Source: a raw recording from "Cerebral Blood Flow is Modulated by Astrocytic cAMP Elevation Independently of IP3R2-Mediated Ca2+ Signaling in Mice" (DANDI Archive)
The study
Astrocytes wrap the brain's blood vessels. The authors ask whether a rise in astrocyte cAMP changes vessel diameter, and whether this needs calcium release through the IP3 receptor type 2 (IP3R2). bPAC, a bacterial enzyme that makes cAMP under blue light, was expressed in mouse cortical astrocytes by AAV. Astrocyte cAMP, astrocyte calcium or labelled plasma was imaged, with control and IP3R2-knockout mice compared.

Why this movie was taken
It is one of several awake one-photon cAMP recordings; this animal is a female IP3R2 knockout, about 15 weeks old, with bPAC in astrocytes. Somatosensory cortex is seen from above. Left: Pink Flamindo fluorescence in astrocytes (brighter when cAMP rises); vessels are dark and single cells are not resolved. Right: smoothed change from the first 18 s (mid-grey none, white brighter, black dimmer; ±12%). Blue light was on from 18.9 to 19.9 s; the even flash then is light leaking into the camera. The clip runs 0 to 119.2 s, 150 frames about 0.8 s apart, each averaging 4 raw frames, excerpted from a longer recording. Motion and bleaching are uncorrected; blood volume, movement and bleaching also alter brightness. Scale not recorded; the view may be rotated or mirrored.

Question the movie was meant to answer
Does astrocyte cAMP signal change after the blue-light pulse in a mouse lacking IP3R2, and if so where, when and for how long?

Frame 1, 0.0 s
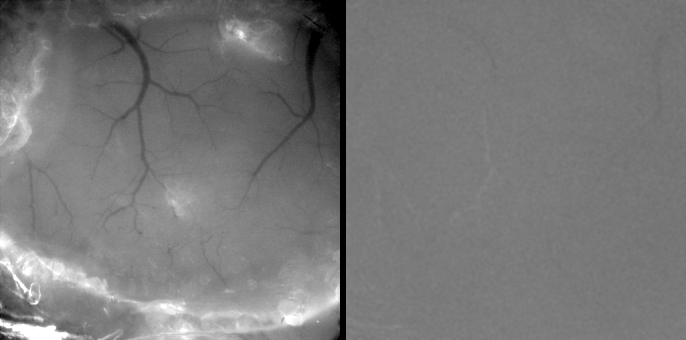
Astrocytes tile the cortex seen here and wrap its vessels with endfeet, so they are placed to pass signals from brain tissue to vessel walls. Their cAMP is normally made by adenylyl cyclases downstream of receptors such as those for noradrenaline, and phosphodiesterases break it down. Here the astrocytes also carry bPAC, which should make cAMP directly under blue light, bypassing the receptors. This mouse lacks IP3R2, the main astrocytic channel releasing calcium from the endoplasmic reticulum, so the coming pulse asks whether cAMP can still rise without it.

Before the pulse, the astrocytes are at rest. Pink Flamindo gives a diffuse glow pooled from many cells, crossed by branching surface vessels that look dark because they carry no sensor and haemoglobin absorbs light. The very bright patches at the window edge and in two spots within it are probably scar, membrane or dense expression, and say little about cAMP.

The change map is almost uniformly at baseline, so no region shows elevated cAMP. A faint brightening along the middle branches of the central vessel tree follows the vessels themselves, which suggests slightly less blood there than the baseline average, or a small brain shift, rather than astrocyte signalling.

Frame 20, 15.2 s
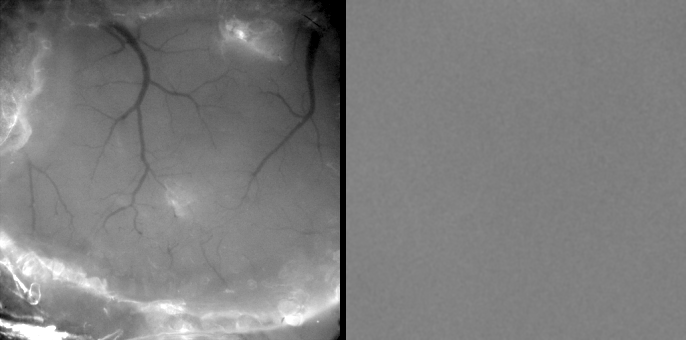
The astrocytes stay at resting cAMP: Pink Flamindo shows no lasting local rise, and by 15.2 s the change map is almost featureless. bPAC has had no blue pulse yet, so this quiet also argues against strong drift in basal cAMP that could be mistaken for a response later.

The passing changes belong mainly to the vessels. From 3.2 s both large vessel trees and some of their branches brighten faintly, most strongly at 7.2 s, with a slight haze in the surrounding tissue. At 8.0 s only a trace is left in the upper central trunk, and from 10.4 to 12 s the same vessels are slightly darker than baseline. A swing both ways within seconds fits a fall and recovery in blood volume, probably spontaneous vasomotion or a shift in arousal in this awake mouse. Brain movement or a focus shift could also contribute, since paired light and dark edges appear at the window margin at 4.0 and 7.2 s. Small vessel-shaped signals after the pulse therefore cannot by themselves be read as astrocyte cAMP.

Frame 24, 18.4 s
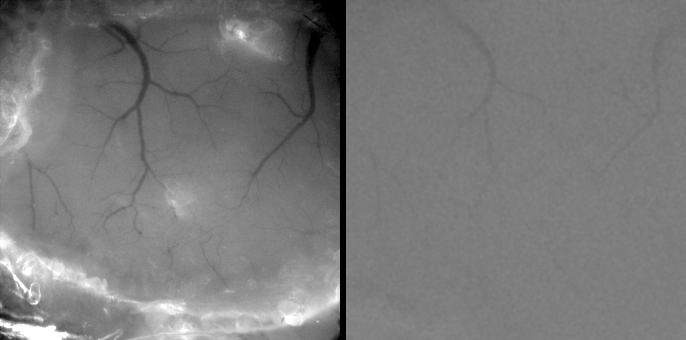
Just before the pulse, the surface vessels are probably taking on more blood. From 16.8 s the central vessel tree begins to darken against baseline, and by 17.6 s both large trees and the small vessels at the side are dimmer. At 18.4 s the central trunk has eased slightly, while the other large tree is at least as dark as before. More haemoglobin in a vessel absorbs more light, so dilation or filling would produce this branching pattern. The slight lag between trees could reflect different vessel types, but this view cannot separate arteries from veins, and brain movement could contribute.

The astrocytes show no cAMP rise: Pink Flamindo would brighten, yet the tissue between vessels is flat or marginally darker. This swing resembles the one around 10 s and, coming before the blue light, cannot be due to bPAC. The pulse will therefore arrive in the middle of a spontaneous vascular fluctuation, so vessel darkening straight afterwards may simply be its continuation.

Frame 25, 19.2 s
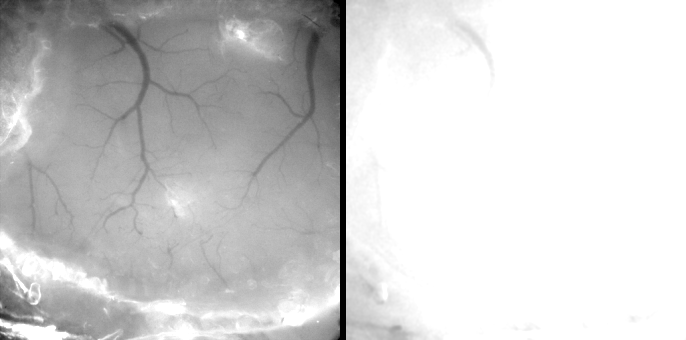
The astrocytes are now receiving blue light, and bPAC is probably switching on. Its flavin-binding domain absorbs the light and its cyclase domain starts turning ATP into cAMP, a step needing neither receptors nor IP3R2. In other work bPAC stays active for some seconds after the light ends, so cAMP could keep building beyond this one-second pulse.

None of that can be read yet. Nearly the whole cortex brightens within one 0.8 s frame and saturates the change map, as expected from blue light leaking into the camera, and this hides any early Pink Flamindo response.

The upper part of the central trunk and the tissue toward that side brighten less. Haemoglobin absorbs blue light strongly, which may explain the trunk; the side-to-side gradient suggests uneven light or leak, so the bPAC dose may also vary. The vascular swing seen before the pulse cannot be followed here.

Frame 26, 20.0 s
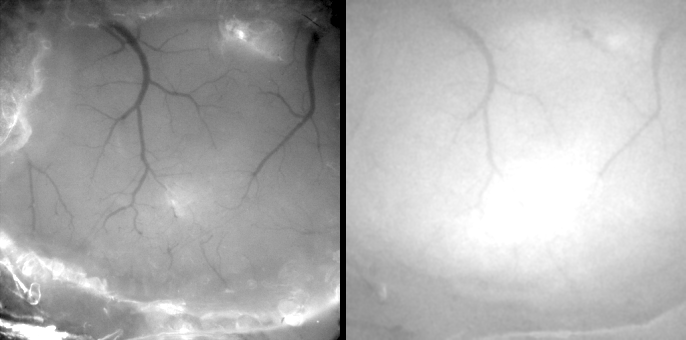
Astrocyte cAMP is probably rising now, in a mouse without IP3R2, as bPAC would predict because it makes cAMP directly from ATP. As the pulse ends the uniform flash falls away, yet Pink Flamindo remains above baseline across most of the tissue, with the strongest rise around the bright patch below the central vessel tree, where the map still saturates. It fades outward and is weak beyond the lower window edge. Vessels stand out as weaker lines, as expected if sensor-bearing tissue carries the signal.

Some leak is probably still included, since even tissue beyond the window edge is about 4% above baseline, so the saturated focus overstates any change in the sensor. The focus does not sit where the flash was brightest, however, so leak alone does not explain it. It may mark the densest bPAC or sensor expression.

One frame cannot settle this: blue light can also transiently brighten some red sensors without any cAMP, although it did little to Pink Flamindo alone in HeLa cells (PMC5544736). Persistence would favour cAMP.

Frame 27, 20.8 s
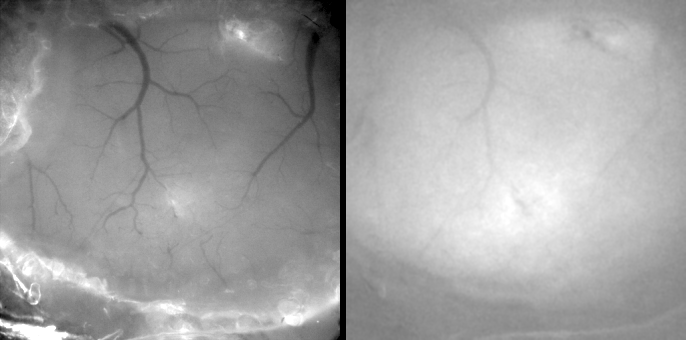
Astrocyte cAMP is probably raised across much of the exposed cortex, despite the missing IP3R2. The blue light is now off, so leak can no longer explain why Pink Flamindo stays above baseline. The rise is strongest around the patch below the central vessel tree, spreads broadly through tissue around it, and weakens toward the lower side and beyond the window edge, as expected if it comes from sensor-bearing cortex.

The signal has nonetheless fallen since 20.0 s and the focus is no longer fully saturated. A drop this fast probably reflects lost leak, or fading light-induced sensor brightening, more than cAMP breakdown, so the earlier focus overstated cAMP there.

The cores of the two bright patches rise less than their surroundings, suggesting fluorescence that responds poorly to cAMP, or slight movement. The second large vessel tree now blends into the tissue, while the central one remains faintly dimmer; neither change establishes a diameter response.

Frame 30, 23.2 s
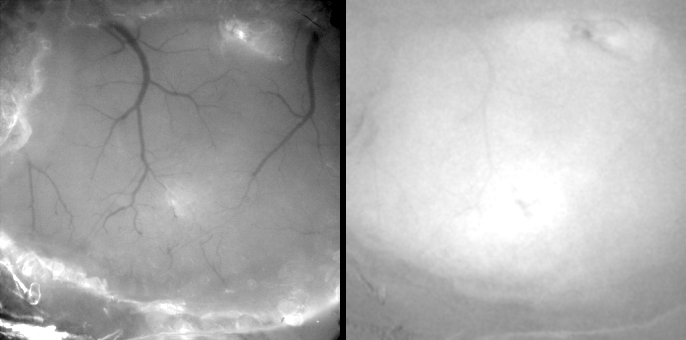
Astrocyte cAMP is probably holding high more than three seconds after the light ended, and without IP3R2. Around the patch below the central vessel tree Pink Flamindo stays about 10.5 to 11% above baseline until 22.4 s. Leak cannot persist in the dark, and light-induced brightening of R-GECO1, a red sensor that also derives from mApple, halves within about a second in other work (PMC3586699), so this steady level favours real cAMP. It fits bPAC staying active after its pulse and making cAMP about as fast as phosphodiesterases remove it.

By 23.2 s the exposed cortex steps up by about one more point and the focus saturates the map again. This is too abrupt for enzymatic build-up, and it is shared: tissue beyond the lower window edge, which barely carries the response, rises by 0.8 point. The vessels, sharper against tissue at 21.6 and 22.4 s, fade just as the tissue brightens. A fall in blood volume would unmask fluorescence in both, and slight movement or a change in illumination could contribute, so the step is not evidence of further cAMP. Vessel diameter itself shows no clear change.

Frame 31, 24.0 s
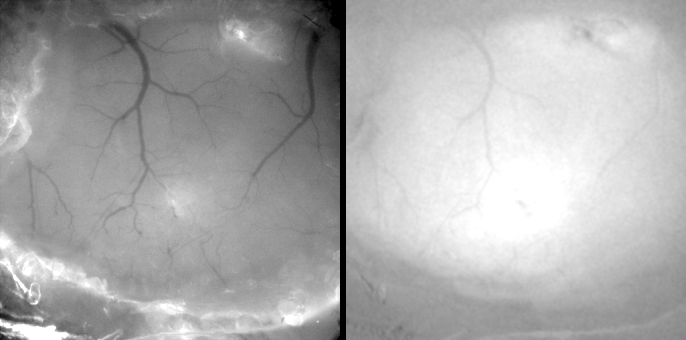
Astrocyte cAMP is probably still high around the patch below the central vessel tree, four seconds after the light ended. Pink Flamindo keeps its gain across most of the exposed cortex, and the saturated area around that patch has grown slightly. Elsewhere the signal is nearly level, so the abrupt step at 23.2 s has not been repeated.

The vessels have meanwhile swung back: the central tree and its branches, the second large tree and the small side vessels again stand out as darker lines, probably because they hold more blood than a moment ago. The tissue has not dimmed with them, so surface-vessel blood and tissue brightness are not locked frame by frame; capillaries may follow surface vessels with a delay. Because tissue beyond the window edge shared the step at 23.2 s and also keeps it, that extra brightness still cannot be credited to cAMP. Sensor-bearing tissue brightens around the vessels, and vascular swings preceded the pulse, so these lines do not yet show cAMP-driven dilation.

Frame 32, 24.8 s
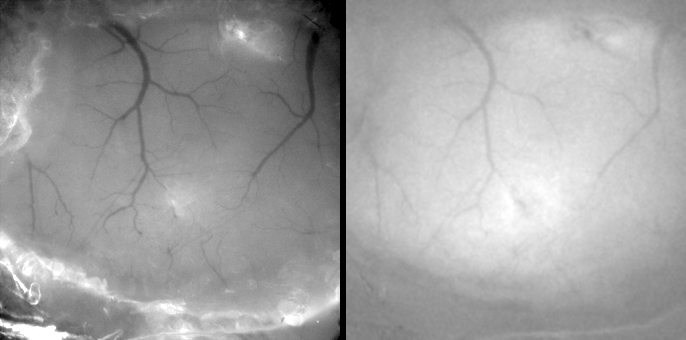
The cortex is probably refilling with blood over still-elevated astrocyte cAMP. In one 0.8 s step, Pink Flamindo dims by 1.5 to 2 points across most of the exposed tissue, back to its level before 23.2 s, and the saturated focus below the central vessel tree shrinks to a remnant. Both large trees and the small side vessels darken further, and fine branches hidden at 24.0 s now show. Phosphodiesterases would be unlikely to clear cAMP this abruptly over so wide an area, whereas more haemoglobin in surface vessels and capillaries would dim vessels and tissue together.

The surface vessels darkened first, at 24.0 s, and the tissue followed. Tissue beyond the window edge also falls by about one point, so slight movement, focus or illumination may share in this step. The whole rise and fall since 23.2 s is therefore probably not cAMP.

Tissue well away from vessels remains 6 to 10% above baseline about five seconds after the light, so a cAMP rise without IP3R2 is still the likeliest reading. Whether cAMP drives this filling, or a spontaneous swing does, cannot yet be told.

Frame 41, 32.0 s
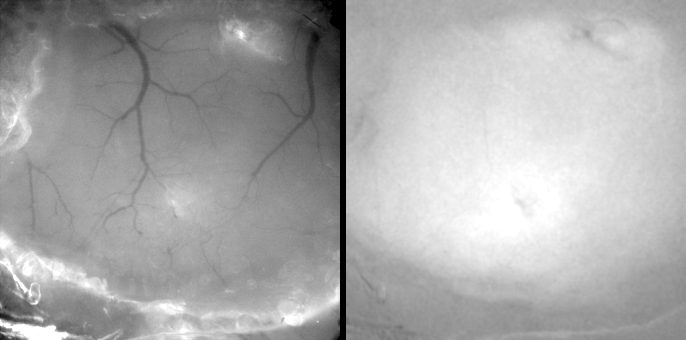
Astrocyte cAMP probably stays on a plateau until about 12 seconds after the light ended, without IP3R2, while blood volume swings on top of it. Pink Flamindo around the patch below the central tree keeps near 10 to 11% above baseline and shows no net growth since the first dark frames, so production by bPAC and removal by phosphodiesterases appear roughly balanced. That persistence is much longer than light leak would last and fits bPAC's slow shut-off (in neurons, currents gated by bPAC-made cAMP halve in about 10 s; PMC8522238).

The vessels release their extra blood unevenly: both large trees fade against the tissue by 27.2 s, the central one darkens modestly again around 28.0 to 29.6 s, and by 32.0 s only a thread of its trunk remains while the second tree is slightly lighter than the tissue. The brightening at 32.0 s, which saturates the focus again, coincides with this and is shared beyond the window edge, so it is probably haemodynamic or movement-related rather than a new burst of cAMP. Vessels brightened far less than tissue through most of the interval, which argues against blood loss as the main source of the signal, although capillaries are unresolved. No lasting dilation or constriction is evident.

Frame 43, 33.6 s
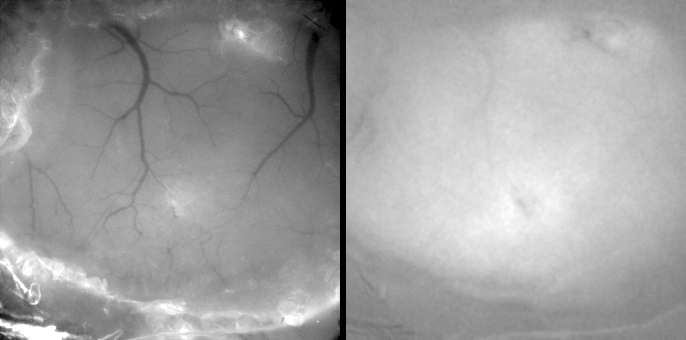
Astrocyte cAMP probably remains raised nearly 14 seconds after the light ended, but the crest at 32.0 s was brief and so is unlikely to have been a fresh burst of cAMP. Pink Flamindo dims across most of the exposed cortex in two quick steps, and the saturated focus below the central vessel tree is lost, though that area stays brightest, about 10% above baseline. Phosphodiesterases may be removing some cAMP, but such fast, widespread dimming more likely reflects blood volume, movement or focus.

The surface vessels briefly stand out again at 32.8 s: the central trunk, its lower branches and the small side vessels turn darker, while the second large trunk stays a lighter line. By 33.6 s most of this has faded. Lighter edges run beside some of the dark lines, and the brain image is shifted by a small fraction of a vessel's width at that moment, so movement probably shapes part of this pattern alongside a brief refilling of the central tree. These lines show no lasting diameter change.

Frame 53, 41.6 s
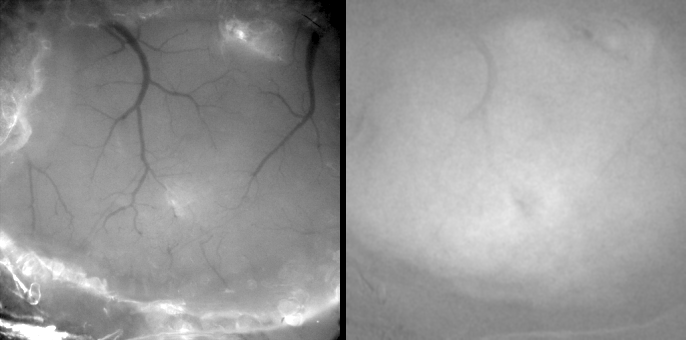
Astrocyte cAMP is probably beginning to decline, but it still appears strongly raised about 22 seconds after the light ended, without IP3R2. Pink Flamindo around the patch below the central vessel tree falls from about 10 to 8% above baseline, yet that region stays brightest and most of the tissue remains well above baseline. Unlike the two quick steps before 33.6 s, this slow fade is what would be expected as bPAC shuts off and phosphodiesterases begin to outpace it. Bleaching may add to it, since the margins beyond the responding tissue dim slightly too.

Blood volume fluctuates on top. The central tree is barely distinct at 36.0 s and darkens along its trunk and branches by 37.6 s. Its lower branches fade around 40.0 s, when the tissue briefly rebounds by about half a point, then the trunk darkens anew at 40.8 s and the tissue dims again. Blood therefore adds to the individual steps, but the downward trend continues through both filling and emptying, so surface blood alone explains it poorly; capillary filling could contribute. The upper trunk may be fuller, but sustained dilation is not established.

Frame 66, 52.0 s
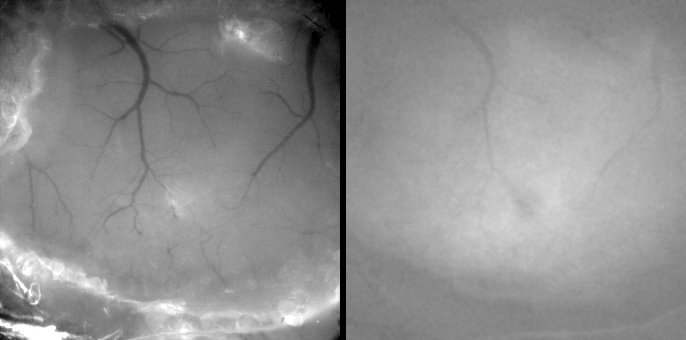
Astrocyte cAMP is probably still falling slowly, and unevenly, about 32 seconds after the light, without IP3R2. Measured against the window margin, tissue on the far side of the central vessel tree has lost about two thirds of its gain, while the tissue around the lower patch has lost only about three tenths. A smaller starting rise does not explain this: tissue between the upper parts of the two trees began with a similar gain and has lost only about a third. Astrocytes on the far side may therefore have less active bPAC or faster cAMP removal, unless a local change in blood adds to it. The margins also dim a little, so bleaching probably exaggerates the overall decline.

Blood volume swings through this fade. The central tree darkens at about 43 to 45 s, again at 47 to 48 s and again at 51 to 52 s, easing in between and nearly vanishing at 48.8 s; the second large tree joins most clearly at the end. A repeat of roughly 4 s lies at the fast end of the vasomotion range described in awake mice, 0.05 to 0.25 Hz (PMC12361817). The tissue is brighter at 43.2 s than at 48.8 s, opposite to what surface blood alone predicts, which strengthens the case for a cAMP decline. The intermittent filling shows no sustained dilation.

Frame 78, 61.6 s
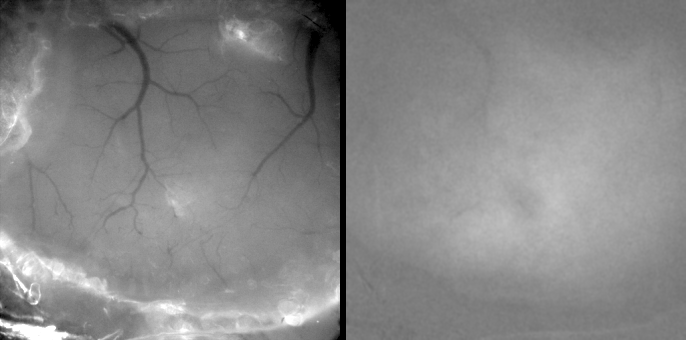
Astrocyte cAMP is probably only about halfway through its decline around the lower patch, about 42 seconds after the light in a mouse without IP3R2. Pink Flamindo there holds nearly level until about 57.6 s, apart from a brief rise at 55.2 s, then dims to about 5% above baseline by 61.6 s. Against the window margin, roughly six tenths of the original gain remains around the patch and toward the second tree, but only about a fifth on the far side of the central tree. Phosphodiesterases outpacing a fading bPAC would produce this slow, uneven return, though the slightly dimmed margins suggest that bleaching again contributes.

The central tree gives up most of its extra blood by 53.6 s, and afterwards its upper trunk darkens only weakly; the second tree stays faintly dark on and off until about 58.4 s. The tissue dims most after the central tree has emptied, so surface blood explains the decline poorly; capillaries remain unresolved.

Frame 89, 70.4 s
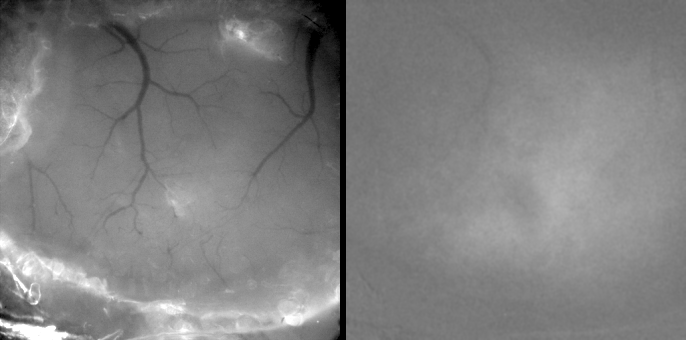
Astrocyte cAMP has probably returned to rest on the far side of the central tree, but not elsewhere: about 50 seconds after the light, still without IP3R2, roughly four tenths of the original gain remains around the lower patch and about half between that patch and the second tree. Pink Flamindo drifts down slowly until 65.6 s, dips at 66.4 s, rebounds by 68.0 s and then dims. Tissue on the far side is now slightly below baseline, as is the window margin, which points to bleaching or blood, since bPAC has no known reason to push cAMP under its resting level.

The vessels briefly lose blood at 67.2 s: both large trees and their branches turn lighter than the surrounding tissue, then reverse by 68.8 s, leaving mainly the upper central trunk faintly dark. The tissue crests one frame later, at 68.0 s. This resembles the swing that peaked at 7.2 s, before any blue light, so it is probably spontaneous, although a focus shift could contribute. Because tissue and margin dim as the vessels refill, blood or a shared change in light probably adds to this last step.

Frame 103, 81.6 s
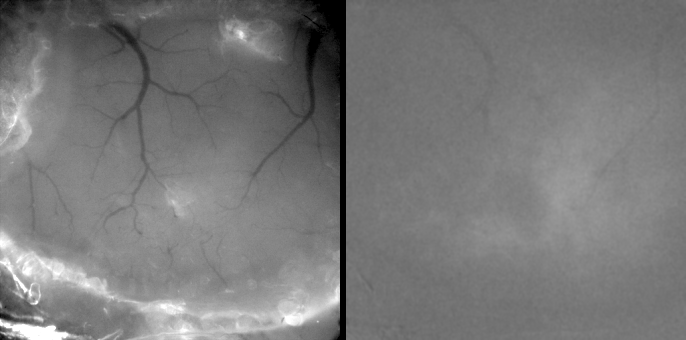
Astrocyte cAMP is probably close to rest on the far side of the central tree but still partly raised nearer the second tree, about 62 seconds after the light, without IP3R2. Pink Flamindo stays nearly level until about 76 s, then dims across the tissue and the margins alike. Dimming outside the responding area is better explained by bleaching, or by a shared change in blood or light, than by phosphodiesterases alone, so the contrast with the margin is more telling than absolute brightness. By that measure about a quarter of the original gain remains around the lower patch and about a third between that patch and the second tree, over a shrinking area; the patch core itself is already near baseline.

Blood volume probably contributes to the late step. The lower central branch lightens at 71.2 and 74.4 s and stays slightly light, while the upper trunk darkens from 76.8 s, and by 81.6 s the second tree also shows a faint dark line. Upper vessels and tissue dim together, as modest refilling would produce. Similar swings preceded the pulse, so this is not evidence of cAMP-driven dilation.

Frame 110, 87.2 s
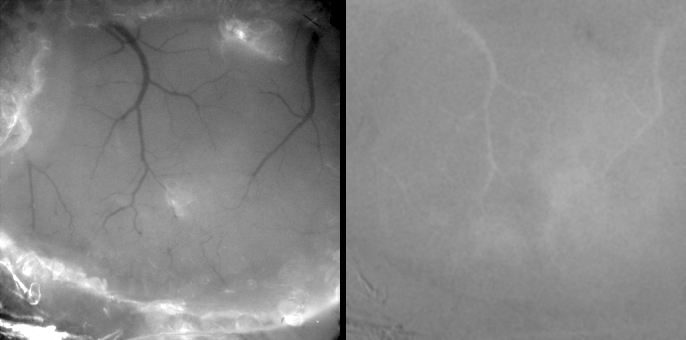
The cortex is probably losing blood for a few seconds, not making a new burst of astrocyte cAMP. The dark traces on the large trees ease around 82.4 s and return faintly at 84.0 s. The lower central branch and small side vessels then lighten from 84.8 s, and by 86.4 s both large trees stand out brighter than the tissue, as expected when less haemoglobin absorbs light. Pink Flamindo brightens across the tissue only at 86.4 and 87.2 s, when the finer branches are already fading, so capillaries may empty slightly after surface vessels.

This brightening reaches the far side of the central tree, which had returned to baseline, as strongly as the patch, unlike the response to light, and about half as much appears beyond the window edge. Paired edges at the window margin around 85.6 s suggest movement, perhaps with arousal. Noradrenaline could then constrict vessels, but in other work brief startle raised astrocyte calcium without a cAMP surge (PMC6981284), so added cAMP is unlikely. The rebound means that bleaching cannot explain all the earlier dimming. A local cAMP residue between the patch and the second tree persists beneath this swing.

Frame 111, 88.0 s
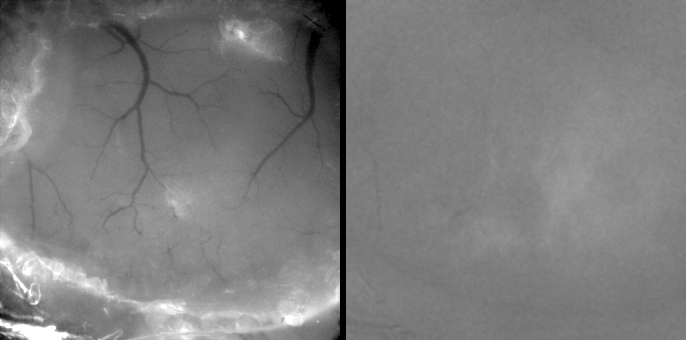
The cortex is probably refilling with blood, which ends the brief loss seen at 86.4 to 87.2 s. Within one 0.8 s step, the light lines along both large trees and their finer branches almost vanish, so surface-vessel blood content is back near baseline with no overshoot into clear darkening. Pink Flamindo dims across the tissue in the same step, including on the far side of the central tree. A rise and fall this quick and widespread fits haemoglobin, perhaps with movement or a focus shift, much better than cAMP being made and cleared, and supports reading the preceding brightening as vascular.

With the vessels nearly invisible, a local contrast remains between the lower patch and the lower end of the second tree, and more faintly below the central tree. Measured against the window margin it is still roughly a third of the original gain there. Because it outlasts the swing and lies within the region that responded to light, a remaining astrocyte cAMP rise about 68 s after the pulse, without IP3R2, is the likelier reading. Uneven bleaching or slow drift could leave a similar contrast.

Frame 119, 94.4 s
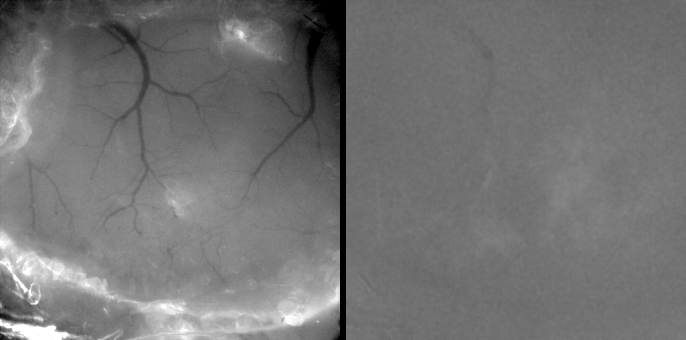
Astrocyte cAMP is probably at or near rest across most of the cortex about 75 seconds after the light, without IP3R2. Pink Flamindo dims unevenly, with a slight recovery at 92.0 s, and by 94.4 s most tissue and the margins lie about 1% below baseline. A fall shared beyond the responding area suggests bleaching plus a change in blood volume or focus, not cAMP driven under its resting level. Only a small contrast remains between the lower patch and the second tree, about a sixth of the original gain there; it shrinks but keeps its place, so a trace of cAMP or uneven bleaching could explain it.

The upper central trunk darkens from 91.2 s, most clearly at 93.6 s when the second tree faintly joins, then eases at 94.4 s. This probably reflects brief filling, but tissue dims further as it eases, so surface blood is not the whole cause. The lower central branch is lighter meanwhile, evenly across its width and without being displaced, which fits slight local narrowing or less blood in that segment better than a sideways brain shift. Such mixed signs do not amount to dilation of the whole tree.

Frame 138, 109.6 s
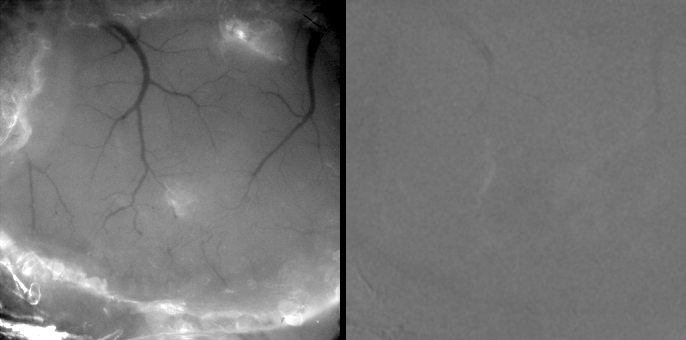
Astrocyte cAMP has probably returned to rest across nearly all of the cortex about 90 seconds after the light, without IP3R2. The last local Pink Flamindo contrast, between the lower patch and the second tree, is still visible at 99.2 s, weakens by 102.4 s and is barely distinguishable by 109.6 s. Slower bleaching there should preserve or widen that contrast, so its fading argues against a bleaching explanation and fits phosphodiesterases clearing the last cAMP; slow drift remains possible. The general brightenings around 96.8 and 101 s are brief and shared by the margins, so they are not renewed cAMP production.

Blood content still varies by segment. The upper central trunk darkens at 98.4 s, again at 102.4 s and at 109.6 s, when a side branch and the second tree faintly join, suggesting modest filling. The lower central branch stays lighter for most of this time, nearly losing that lightness only at 98.4 s when the tree above fills; it has not moved, so slight narrowing is more likely than a brain shift. Neither shows a diameter response of the whole tree to cAMP.

